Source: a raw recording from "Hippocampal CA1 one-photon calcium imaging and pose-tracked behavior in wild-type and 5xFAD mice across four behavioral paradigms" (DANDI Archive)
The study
Wild-type and 5xFAD (amyloid model) mice were imaged through a GRIN lens with a head-mounted miniscope in open fields and a contextual fear task. In the plain open field, sessions ran on three days, with saline or the NMDA-receptor blocker MK-801 injected before day 2. The collection is for asking how CA1 cells represent place, movement, objects and context across days, genotypes and treatments.

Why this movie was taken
One of many recordings, not picked for its content. Wild-type male F37, 13 months, saline control, day 2, freely moving in a round 98 cm arena. GCaMP6s brightens as calcium rises. Left: fluorescence, fixed contrast. Right: local dF/F above each pixel's 30th percentile in this clip, diffuse background subtracted, black 0 to white +35.5%; field-wide changes show only on the left. The 59.43 s clip (178 frames, about 0.34 s apart, each averaging 10) starts 145 s into the session, about 4 min after injection. Pixels 2.53 µm. Authors' motion correction; lossy compression leaves blocky texture. Scored behaviour: by the wall throughout, speed about 1 cm/s, auto-scored rearing at 0.0-7.8, 8.3-13.3, 13.8-41.0, 41.9-50.5 and 51.5-57.6 s.

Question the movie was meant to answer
Where and when does CA1 fluorescence change during this minute, and does any change relate to the scored behaviour?

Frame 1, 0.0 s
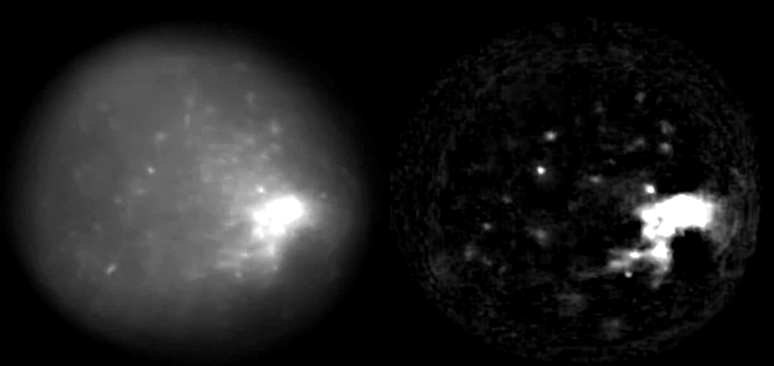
CA1 pyramidal cells lie in a thin sheet beneath the lens. When one fires a burst, voltage-gated and NMDA-receptor channels admit calcium, GCaMP6s binds it and brightens, and the signal fades over seconds as pumps and exchangers clear the ion. In other CA1 recordings, activity is sparse: a few scattered place cells fire as the animal moves, and neighbouring cells need not share a field. Here NMDA receptors are unblocked, and the question is whether activity follows this nearly stationary wild-type mouse's scored rearing.

The sheet is in two states at once. Over most of it, isolated soma-sized spots stand above baseline, as expected from a few independently active cells. Toward one edge, a contiguous patch about 170 by 110 µm exceeds the top of both the dF/F and raw scales, with lobes and strands trailing from it. Calcium is therefore probably high across many neighbouring cells and their processes, with scattered light filling the gaps.

So dense a patch is unlike place coding. I suspect a local calcium microwave, as described after viral GCaMP expression under the synapsin promoter (200-300 µm wide, 5-25 µm/s; PMC11265795). In a clip of this same mouse from the day before, a similar patch arises at the same site and slides at about 15 µm/s, which supports that reading. A focal epileptiform discharge remains possible. One frame cannot show spread, and although rearing is scored now, that is only coincidence in time.

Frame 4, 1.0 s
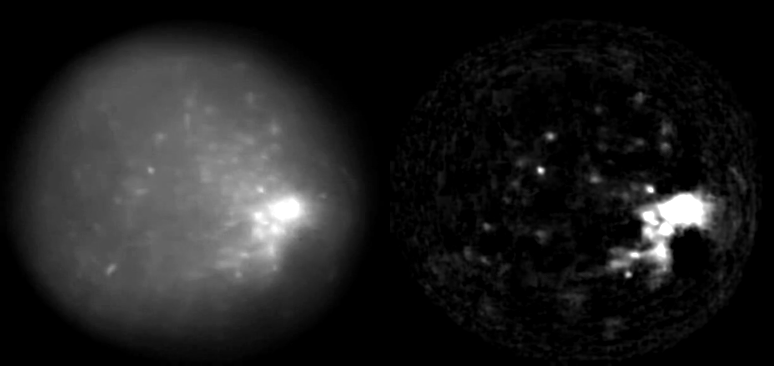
The patch is losing calcium rather than recruiting new cells. Over this second its lobes on the side facing the field centre dim and separate into several roughly soma-sized bodies, and the strands fade slightly. The saturated core narrows in raw fluorescence too, so this is not just a product of the dF/F baseline. The decline is gradual, as expected when pumps and exchangers clear calcium and GCaMP6s slowly releases it, with few new bursts to replace it.

The separating bodies support many neighbouring cells having been loaded together, with scattered light filling the gaps. No front advances into surrounding tissue, so we are probably seeing the recovery of an event that began before the clip. That fits the back of a slow wave or the tail of a focal discharge; this second cannot separate them.

Isolated cells elsewhere hold nearly steady, so the fall is mainly local. Rearing is scored throughout, so no scored change in behaviour accompanies it.

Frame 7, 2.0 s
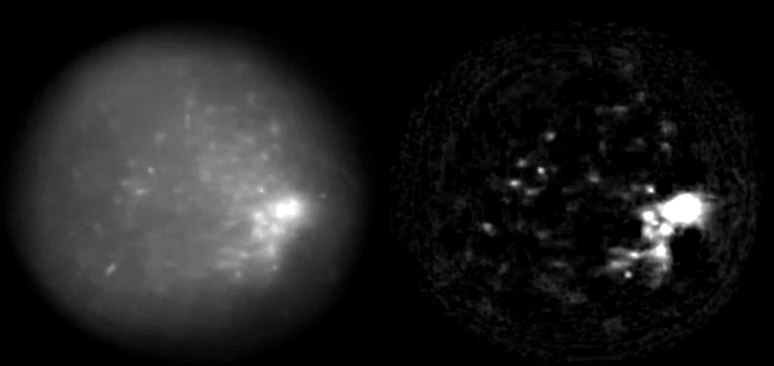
Two processes now run separately in the sheet. In the middle of the field, far from the patch, a small group of about three or four cells takes up calcium. Their soma-sized spots are faint at first, brighten over roughly 0.7 s, and then level off or dip slightly; the raw fluorescence brightens there too. That fits bursts in a few pyramidal cells within a fraction of a second of each other, followed by slow GCaMP6s decay. An already active neighbour dims slightly meanwhile, so the cells are not all driven alike.

The patch keeps clearing calcium: its saturated core shrinks and the bodies beside it stand further apart. Nothing bright advances from it toward the new group, so a spreading wave is an unlikely cause. Shared input, perhaps during a brief population event such as a sharp-wave ripple, is a guess that calcium alone cannot test. Rearing is scored throughout, so the group's onset matches no scored behavioural transition.

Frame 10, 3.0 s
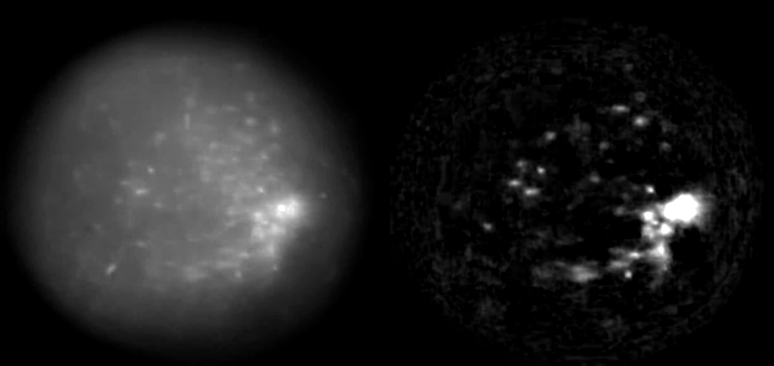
A new stretch of the sheet is taking up calcium beside the declining patch. Past the tip of its trailing strands, away from the core, a diffuse band appears faintly within about 0.4 s and keeps brightening to the end of the interval, also showing faintly in raw fluorescence. Its blurred, elongated form suggests processes or slightly out-of-focus cells, so we cannot count neurons in it.

This qualifies my earlier reading of recovery alone: the core keeps dimming while tissue next to the strands activates. That sequence could be a wave moving on, but the band brightens largely in place, without a clear advancing front. Near-synchronous input fits better, because two distant sites gain in the same 0.34 s sample, near 2.7 s: a soma-sized spot in the sheet above the patch, probably one cell bursting, and one member of the mid-field group, which climbs again by about half while the others dim. Scored rearing continues, so no behavioural transition marks these onsets.

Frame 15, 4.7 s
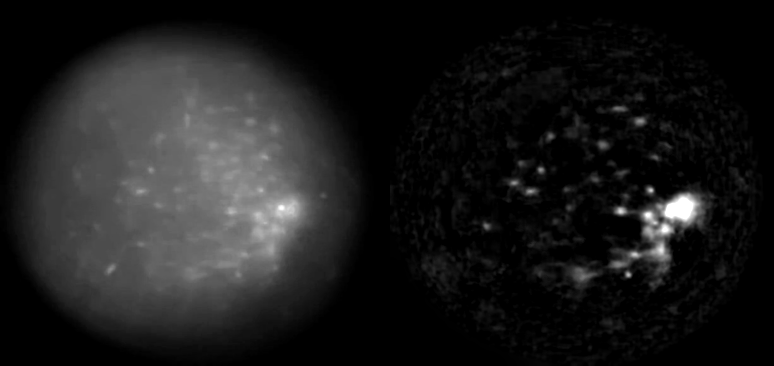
A single cell next to the patch, on its field-centre side, now loads calcium while its neighbours recover. Its soma-sized spot roughly doubles in place through the interval, with a matching point in raw fluorescence and only a slowing gain by 4.7 s, so several spikes or bursts probably add up before GCaMP6s can decay. A second cell, far above the patch, brightens later, near 4.4 s, so the two were not driven by one synchronous input.

The diffuse band holds for part of the interval and then fades where it formed. Because it does not travel, a wave moving on from the patch becomes less likely, and transient local activation fits better. The mid-field group also dims.

The patch's saturated core loses about a third of its area. It stays above the scale because it began so far over it, not because its calcium is holding: its raw excess is falling toward half in roughly 4 s, about the pace at which an isolated mid-field cell active at the start of the clip has lost half its signal. Clearance after a strong load is therefore enough to explain the patch, without continued firing. Scored rearing is unbroken, so these staggered onsets match no scored transition.

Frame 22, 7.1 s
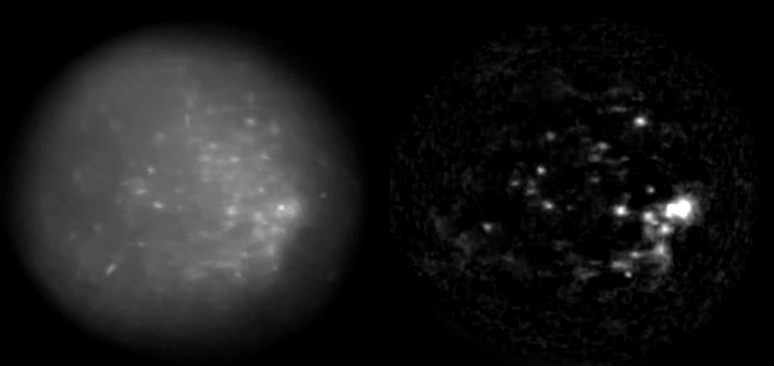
Single cells are still loading calcium on their own schedules while the patch beside them recovers. The bright cell high above the patch, already lit since about 2.7 s, nearly doubles between 5.0 and 5.7 s, holds to about 6.4 s and then dips. A step that quick fits a fresh burst on top of calcium not yet cleared. A weaker cell between it and mid-field gains over the same samples, so these two may have shared an input. The cell on the patch's field-centre side, which had been slowing, gains again by 7.1 s, probably from renewed firing. From about 6.4 s two mid-field cells rise together, one newly lit and one already loaded, while another earlier group member nearby fades. Independent turnover still dominates, with brief local coincidences inside it.

The diffuse band has largely faded without travelling, further weakening a moving wave. The core shrinks into a main body with a smaller lobe, probably separate sources emerging as overlapping fluorescence falls; it still exceeds the scale only because it started so bright.

Rearing is scored throughout, so these opposite changes cannot all follow that state.

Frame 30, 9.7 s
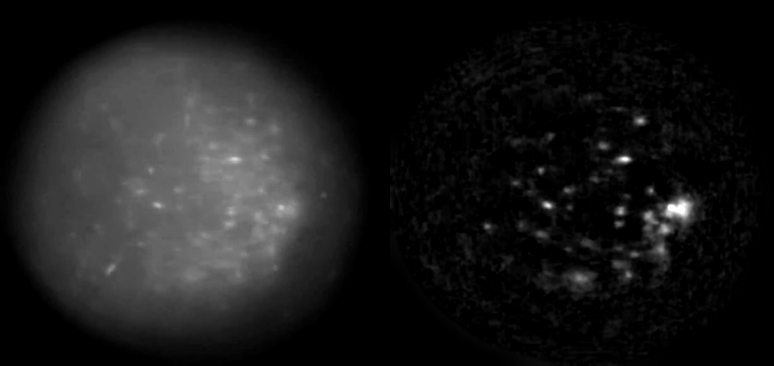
The whole field brightens slightly around the first scored break in rearing (7.8-8.3 s), while several cells turn on in sequence and the patch keeps losing calcium. Away from the patch, raw fluorescence rises about 4-5% between 7.7 and 8.4 s and is back by about 10 s. Activity in many processes and out-of-focus cells could cause so uniform a change, but blood volume, focus or head movement could too.

The local onsets spread over a longer time. Between 7.4 and 8.1 s, a cell next to the one on the patch's field-centre side brightens in place, then holds as that neighbour dims. Higher in the sheet, an elongated source already faint at 8.1 s climbs until about 9.7 s, also in raw fluorescence. Its gradual gain suggests repeated spikes or bursts, with its shape probably reflecting a tilted soma, processes or two close cells. A mid-field cell flares at 8.4-8.7 s and fades by 9.4 s; another then gains calcium, and the site of the earlier diffuse band lights again.

These separated, staggered onsets favour independent firing over a shared volley or wave. Two fall near the break, but similar onsets occurred during unbroken rearing, and so brief a gap may be a scoring dropout. The patch's core now resolves into two lobes.

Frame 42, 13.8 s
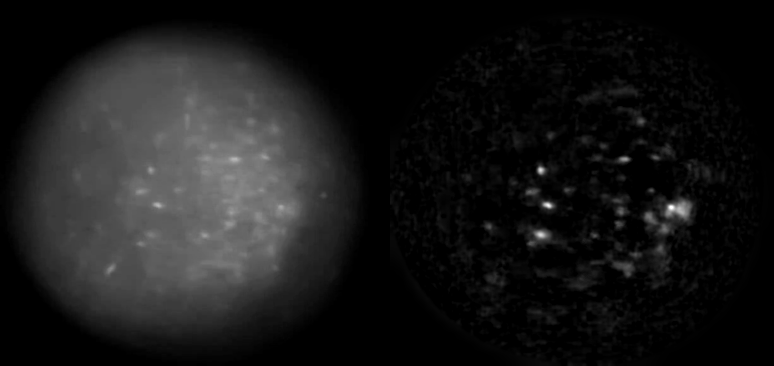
Three mid-field cells gain calcium almost together. The lowest, faint earlier, begins to climb near 12 s and rises fastest from 12.8 to 13.4 s; the one between dips and then steps up by 13.1 s; the uppermost steps up in that same sample and keeps brightening to 13.8 s, with a matching point in raw fluorescence. Renewed bursts are the likely cause. The middle and uppermost cells also rose together near 7 s, so shared input or similar tuning now fits them better than independent firing, although the lowest cell's earlier start argues against one volley driving all three. All three rises start before the 13.3-13.8 s break in scored rearing, so the break cannot have triggered them, and this time the field as a whole does not brighten.

The patch keeps recovering. Its broad lobe finally drops below saturation, leaving a soma-sized point, probably one still-loaded or still-firing cell standing out from the glow of out-of-focus cells and processes. The elongated source and the low diffuse source also fade, consistent with activity ending and calcium being cleared.

A second diffuse band forms near the patch's strands around 10.4 s, then weakens without travelling, so brief local neuropil activation again fits better than a wave.

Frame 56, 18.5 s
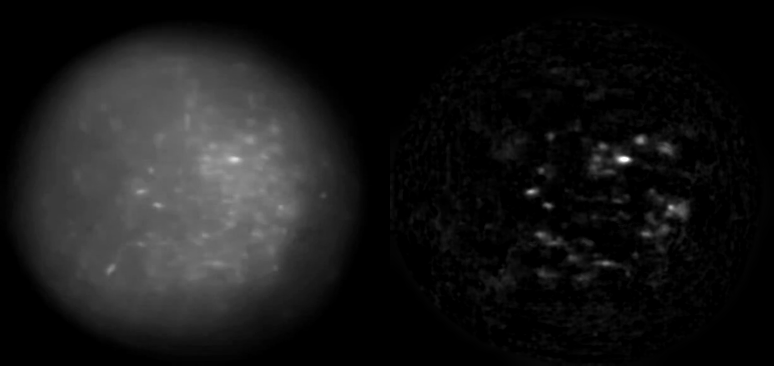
Activity in the sheet shifts from the mid-field cells to a local group above the patch. The elongated source there, which had been fading, reverses after 16.1 s and climbs to saturation by 18.5 s, brightening in raw fluorescence too. This probably reflects a new train of spikes in the same cell or cells. A diffuse glow forms beside it by 16.8 s, and two soma-sized spots on its other side strengthen by 17.8 s. Shared input could recruit such neighbours; scattered light may add to the glow but does not readily explain separate spots. No front links them to the patch.

In mid-field, the earlier trio fades as a fourth cell brightens to about 16 s, holds, then declines. An elongated low source also rises by 16.1 s and weakens after 16.8 s. The patch's bright point drops below saturation, so its recovery is nearly complete but not over.

Rearing resumes at 13.8 s, but the group above the patch activates about 3 s later, within unbroken rearing, so no scored transition marks it.

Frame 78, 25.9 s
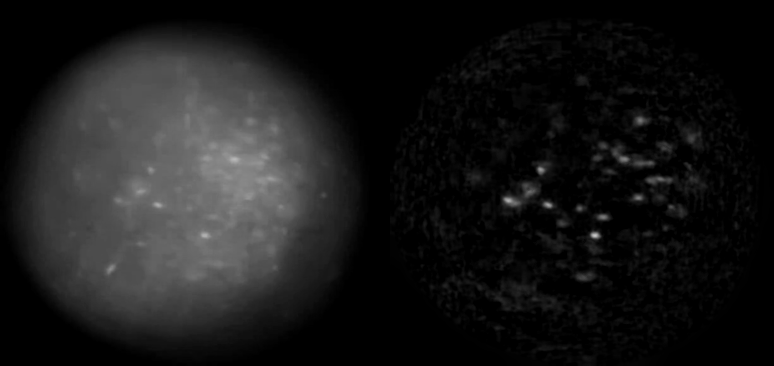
Firing moves from the group above the patch back to mid-field, through a different set of cells. The elongated source above the patch peaks near 18.5 s, stays bright until about 22 s, then declines faster. A lobe beside it remains visible at 23.5-24.5 s before also fading, so a neighbouring cell or process probably fired later. Between that source and the former patch, another cell brightens within about 0.7 s, by 21.5 s, and then slowly dims.

At the far side of mid-field, a faint source at 22.2 s climbs almost to saturation by 23.5-23.8 s. Its surrounding glow could be out-of-focus neighbours or scattered light. As it dims, at least four separate mid-field sources step up between 24.5 and 25.2 s. Among them are two of the cells that rose together near 13 s and the lower cell, which flares further by 25.9 s with a matching raw point. Their onsets fall within two samples of each other, so shared input to part of the sheet is the better guess here, although calcium at this rate cannot show true synchrony.

The patch is now only a faint remnant, its calcium largely cleared. Rearing is scored throughout, so the turnover needs no scored behavioural change.

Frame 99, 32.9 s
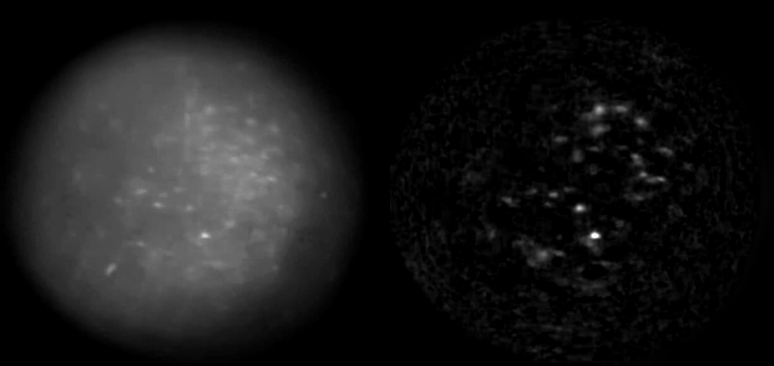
A few cells fire again rather than a wholly new set taking over. The lower cell that began to flare by 25.9 s saturates by 26.9 s, fades to 31.6 s, then saturates again by 32.9 s, in raw fluorescence too. A mid-field neighbour just above it follows the same course. Rising together twice suggests a shared drive, such as common input or a joint preference for the animal's place or posture. Two coincidences are weak evidence, but they qualify my earlier emphasis on independent firing.

The first rise also coincides, within about a second, with gains in a cell high in the sheet and in an elongated source below it, both of which then decline slowly, as expected when calcium clears after a burst. Beside the elongated source, another brightens by 30.6 s. A different upper cell rises by 31.6 s, joined by nearby spots at 32.9 s, while the far mid-field pair largely fades.

No saturated patch or moving front returns. Rearing is scored throughout, so neither joint rise marks a scored transition.

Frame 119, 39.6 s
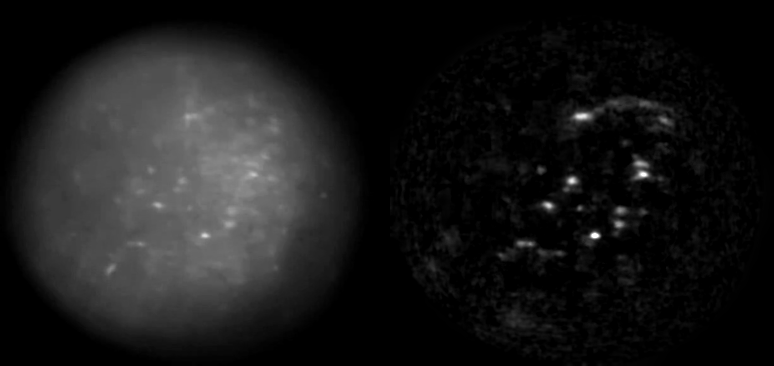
Firing passes through separate cells in turn, and the pair that rose together twice now separates. The lower cell fades steadily from 33-34 s to about 37.6 s, then jumps back to saturation by 38.3 s. A step on a falling signal means a new burst. Its neighbour above keeps fading and does not join, which weakens my suggestion of a shared drive, or at least means the two do not always follow it together.

Another mid-field cell climbs over about 2 s, saturates by 35.9 s, and then declines as calcium clears. Between 36.6 and 37.3 s, a cell toward the sheet's brighter side jumps and stays high, while a close neighbour strengthens less. In those same samples, two adjoining sources low in the sheet light together and then fade, so inputs may briefly have reached distant parts of the sheet at once. High in the sheet, an elongated source builds to 39.6 s, and the row of spots beside it gives way to a faint continuous arc. The arc could be active processes, but slight tissue movement along a vessel edge could also produce it.

Rearing is scored throughout, so these onsets mark no scored transition.

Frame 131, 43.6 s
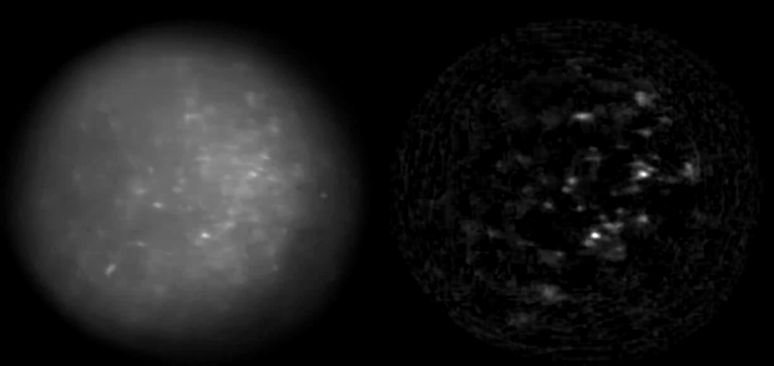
The sheet brightens broadly but weakly. Raw fluorescence begins to rise across most of the field at about 40.3 s, is roughly 4% up by 41.0 s, eases, and reaches 5-7% between 42.3 and 43.6 s. The gain is nearly even across cell-rich and cell-poor parts. Many CA1 processes and out-of-focus cells loading calcium together could cause this, but blood-volume change, focus shift or illumination could too.

Local recruitment is easier to trust. A diffuse source in upper mid-field, close-set spots beside the persistent lower cell and another spot high in the sheet all switch on between 40.3 and 41.0 s, then weaken slowly. Onsets this close at separate sites suggest shared input. The two older mid-field cells decline, probably clearing calcium. From the still-active cell on the brighter side, a faint strand becomes visible, and a diffuse lobe at its far end brightens to about 43.0 s. This could be process activity, but no clear front travels along it.

The arc breaks up by 42.3 s, leaving separate sources. The brightening falls near the 41.0-41.9 s rearing break, as a smaller one did near 8 s, but both it and the local onsets begin just before this break and outlast it. The break cannot have started them, although a movement leading into it might have.

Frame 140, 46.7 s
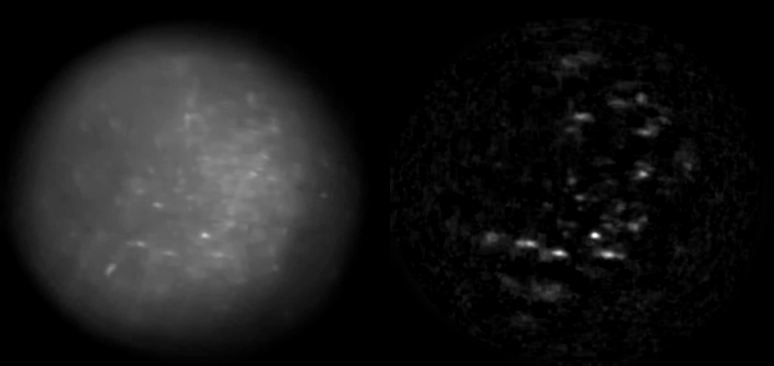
A row of cells low in the sheet takes up calcium as the field-wide brightening subsides. One end of the row is not new: the first source to appear, by 44.7 s, is one of two adjoining sites that lit together near 37 s. It builds for about a second. Then, between 45.7 and 46.3 s, its partner, a compact cell beside it and an elongated source below the persistent cell all rise, and the last two strengthen further by 46.7 s. The sharper ones also show in raw fluorescence, so bursts in cells or nearby processes are likely. The persistent lower cell, which had been fading, steps up within the same second.

Recruitment at separate spots, including one well beyond the others, argues against a front travelling along the row. Shared excitatory input fits the close later onsets, but the first cell led by over a second.

The cell on the brighter side and its distant lobe dim. Raw background is back at its earlier level before most of the row activates, so the broad rise was transient and separable from this local firing. Rearing is scored throughout, so no transition marks the row's onset.

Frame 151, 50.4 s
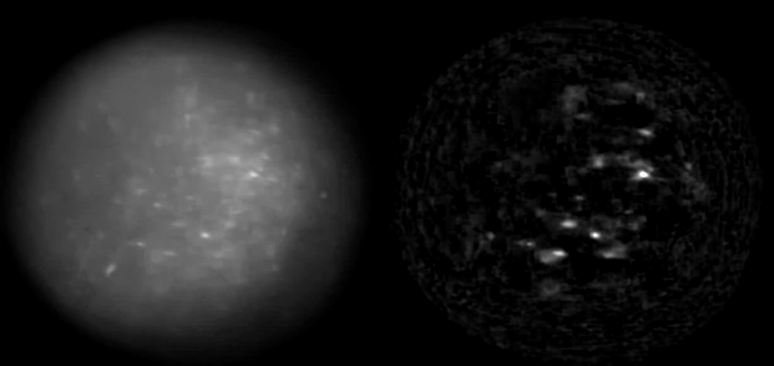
The cell on the sheet's brighter side fires again. It gains calcium from 46.7 s, saturates by 48.0 s and stays high to 50.4 s, with a strong matching raw signal. A single burst would be decaying by then, so continued spiking probably sustains it. A close neighbour strengthens by 48.0 s, as when this pair last rose at 36-37 s. That repeat hints at shared input or tuning, although scattered light could add to the weaker source.

The low row breaks up unevenly: its first source and the elongated cell fade, while the compact cell stays loaded and a diffuse neighbour brightens beside it from 48.0 s. Such different durations suit separate firing after a loosely shared onset. Another cell, just above the row, appears by 49.4-49.7 s and strengthens by 50.4 s, as the persistent lower cell stops fading and rises again. The elongated source on the field-centre side of the active pair, last strong near 17-22 s, also begins to return.

From about 49.7 s, these gains are joined by raw fluorescence across the whole field, up 6-8% in under a second. Widespread process and out-of-focus activity is one cause; blood volume, focus or head movement are others. All these onsets precede the end of scored rearing at 50.5 s, so that transition cannot have triggered them, although the field-wide rise again comes close to a break.

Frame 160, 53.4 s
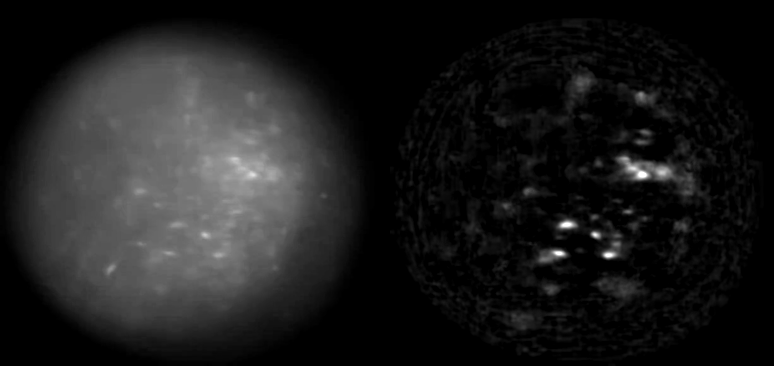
The whole field is at its brightest since the patch faded, and within it the strand beside the active cell on the sheet's brighter side loads calcium again, this time more strongly. Raw fluorescence stands about 10% above its earlier level at 50.7 s, eases near 51.5 s and reaches about 11% by 52.4 s, holding to 53.4 s. Against that broad rise, the distant lobe brightens from 51.0 s and is strongest near 51.4-51.7 s. As it fades, the active soma steps up again, a cell beside it fills in, and by 53.4 s a separate bright body stands on the lobe's side of the soma, in raw fluorescence too. The peak therefore shifts inward. Staggered firing of overlapping cells and processes could produce this; a slow local calcium wave is also possible, but the whole strand is faintly lit early, so no clean front is seen.

Lower down, the cell above the row saturates by 51.0 s and stays high, probably through continued spiking. The persistent cell dims late, while a compact source emerges at the fading elongated one and saturates by 53.4 s, suggesting renewed or neighbouring firing.

The lobe's main rise and much of the field-wide brightening overlap the 50.5-51.5 s rearing break. That repeats the pattern near 41 s and hints at a link with posture or movement, but the broad rise began before the break, the lobe was already faintly lit by 49 s, and both continue into renewed rearing.

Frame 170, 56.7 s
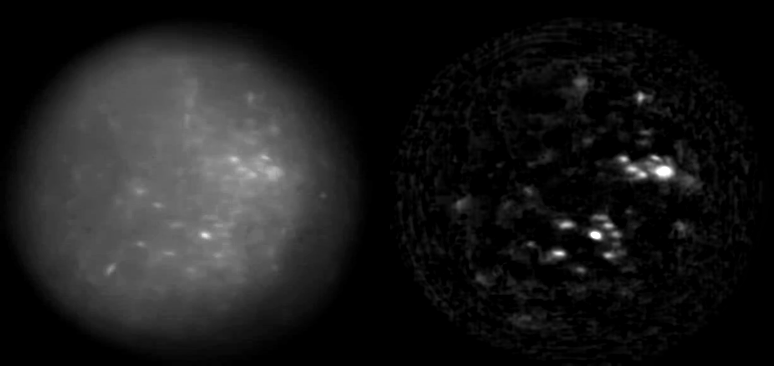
The body beside the active cell on the sheet's brighter side takes over as the strongest source. It gains calcium from 53.4 s, saturates by about 55 s and stays there to 56.7 s, while the older soma fades in dF/F and raw fluorescence. Continued spiking in the body probably sustains its calcium as the older cell clears its own. The body brightens in place between that cell and the distant lobe, and the lobe itself brightens modestly again at 55-56 s, which fits separate sources firing in turn better than a wave still moving inward. A small source above the body appears by 54.7-55.1 s and strengthens, perhaps through shared input.

Lower down, the persistent cell dips, then regains saturation by 55.1 s, with a clear raw point, so it has probably fired again. Close-set spots beside it rise in steps from 54.1 s, as they did around 41 s. The cell above the row and the compact source below the persistent cell decline, probably clearing calcium.

The field-wide brightening slowly drains, losing about half its gain by 56.7 s, while these local sources stay high, so the two are separable. The spots' and the lobe's renewed gains now fall within unbroken rearing, weakening any tie between them and the rearing breaks.

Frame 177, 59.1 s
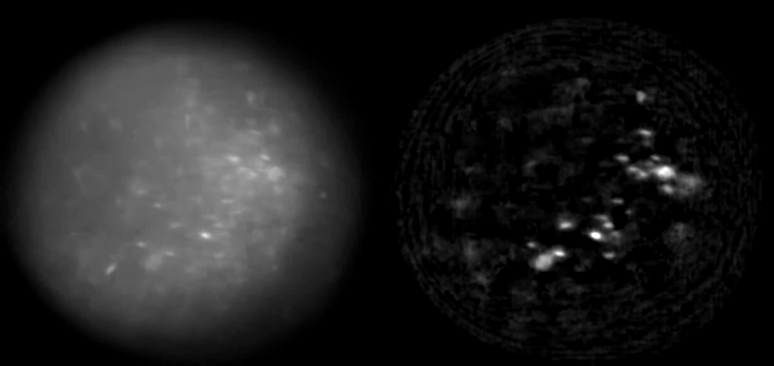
The whole field brightens again just after scored rearing ends at 57.6 s, and several separate sources take up calcium with it. Raw fluorescence climbs about 8% from 57.4 to 59.1 s, as the animal's mean speed edges up to about 2 cm/s. Widespread process activity, blood volume or a focus change with head movement could each contribute.

A source above the active group on the sheet's brighter side is clear by 57.8 s and strengthens. A small spot below the bright body follows by 58.8 s, and the distant lobe gains modestly after 58 s. Low in the sheet, a broad source beside a compact loaded cell appears by 58.4 s and builds to 59.1 s, also in raw fluorescence. Its blurred outline suggests out-of-focus cells or processes rather than one sharp soma. The bright body weakens slightly, probably clearing calcium as firing slows, while the persistent lower cell stays loaded. The new sources lie far apart, so shared input fits better than a spreading wave.

Four of the five scored ends of rearing (7.8, 41.0, 50.5 and 57.6 s, but not 13.3 s) have now come with a field-wide rise, though at 41.0 and 50.5 s it started first. That is the better candidate for a link with posture or movement. The lobe is a weaker one, because it also gained near 49 and 55-56 s within scored rearing.

